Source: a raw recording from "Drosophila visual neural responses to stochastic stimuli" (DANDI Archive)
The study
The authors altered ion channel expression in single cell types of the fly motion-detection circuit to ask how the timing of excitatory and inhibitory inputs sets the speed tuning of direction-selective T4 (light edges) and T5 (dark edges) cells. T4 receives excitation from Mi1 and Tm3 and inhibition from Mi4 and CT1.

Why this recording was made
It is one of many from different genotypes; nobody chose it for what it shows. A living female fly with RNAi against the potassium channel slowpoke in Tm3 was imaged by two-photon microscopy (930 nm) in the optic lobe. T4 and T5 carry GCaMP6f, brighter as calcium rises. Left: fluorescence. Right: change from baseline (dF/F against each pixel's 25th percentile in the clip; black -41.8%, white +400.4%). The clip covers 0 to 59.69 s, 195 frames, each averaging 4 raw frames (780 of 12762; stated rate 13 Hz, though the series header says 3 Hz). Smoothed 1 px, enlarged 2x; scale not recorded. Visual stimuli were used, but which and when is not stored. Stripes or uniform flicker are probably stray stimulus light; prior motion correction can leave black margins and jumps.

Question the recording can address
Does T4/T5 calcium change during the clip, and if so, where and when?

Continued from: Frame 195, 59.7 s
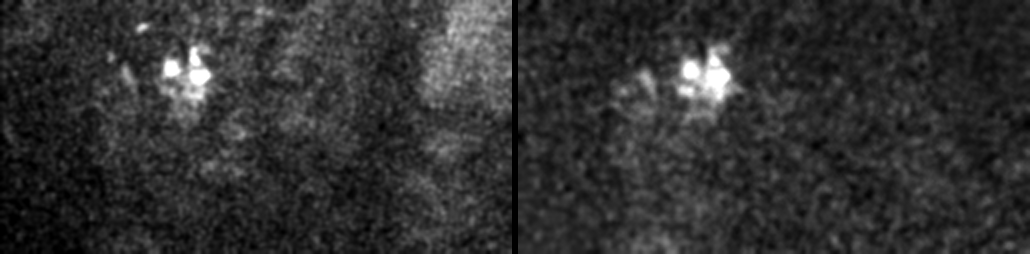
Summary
T4 and T5 compare light or dark signals from neighbouring points in space. Motion their way aligns excitation against inhibition, so the cells depolarise, calcium enters and GCaMP6f brightens. Neighbouring columns view neighbouring points, so an edge should light groups in turn. T4/T5 calcium was near rest until about 8 s, then rose in five episodes. The first (main wave 9.8 to 12.3 s) and second (22.8 to 24.6 s) passed toward the reference-spot edge along one strip of neuropil. The third (32.3 to 35.4 s) and fourth (44.6 to 47.4 s) ran the other way along a neighbouring strip. The fifth, after a prelude from about 56 s, repeated the first in largely the same neurites 48 s later and was unfinished at 59.7 s. A diffuse background, probably stray screen light, rose with the first, third and fifth waves and fell with the second and fourth. Light and dark edges moving in two opposite directions, repeated after four presentations, would explain this. Groups stayed strong for about 0.3 to 0.6 s, and complete waves crossed in about 2 to 3 s. With Tm3 slowpoke knocked down, the cells still responded and were silent in both steady light and steady dark, without visible after-discharge.

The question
Yes: T4/T5 calcium clearly changes, and the movie answers where and when within the imaged plane. Neurites are quiet at 0.0 s, strongly active near the reference-spot edge at 12.3 s and in the neighbouring strip in mid-field at 33.5 s, and active again in the first strip at 59.7 s. At 48.3 s only a weak pair and a trace at the opposite edge remain. The reference spot stays nearly fixed, so drift does not explain these steps. The answer is partial for anatomy and cause: T4, T5 and their layers are not labelled, and the stimulus is inferred from the background light. The same clip cannot show an effect of the knockdown on speed tuning.

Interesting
1. Opposite waves use different, neighbouring strips of neuropil. They are probably terminals in adjacent lobula plate layers, where other work places T4/T5 subtypes of opposite preference side by side [PMC5582866]. Confidence: moderate to high for two strips, moderate for layers. Test: register each strip to layer markers while showing timed edges.

2. Successive waves in one strip come with opposite changes in background light, so the first, third and fifth are probably T4 responses to light edges and the second and fourth T5 responses to dark edges. The second and fourth were weaker, but whether that reflects cell type, contrast or the knockdown is open. T5 could serve as a partial internal reference, since Tm3 drives T4. Confidence: moderate. Test: logged edges of both polarities, compared with genetic controls.

3. The knob pair near the reference spot is strong as the first and second waves end, at 12.3 and 24.3 s, and fires more weakly at 45.2 and 48.3 s around the oppositely directed fourth wave. It may respond weakly to non-preferred motion, or to a separate stimulus event. Confidence: moderate for the recurrence, low for the cause. Test: single-cell labelling with timed edges of both directions and polarities.

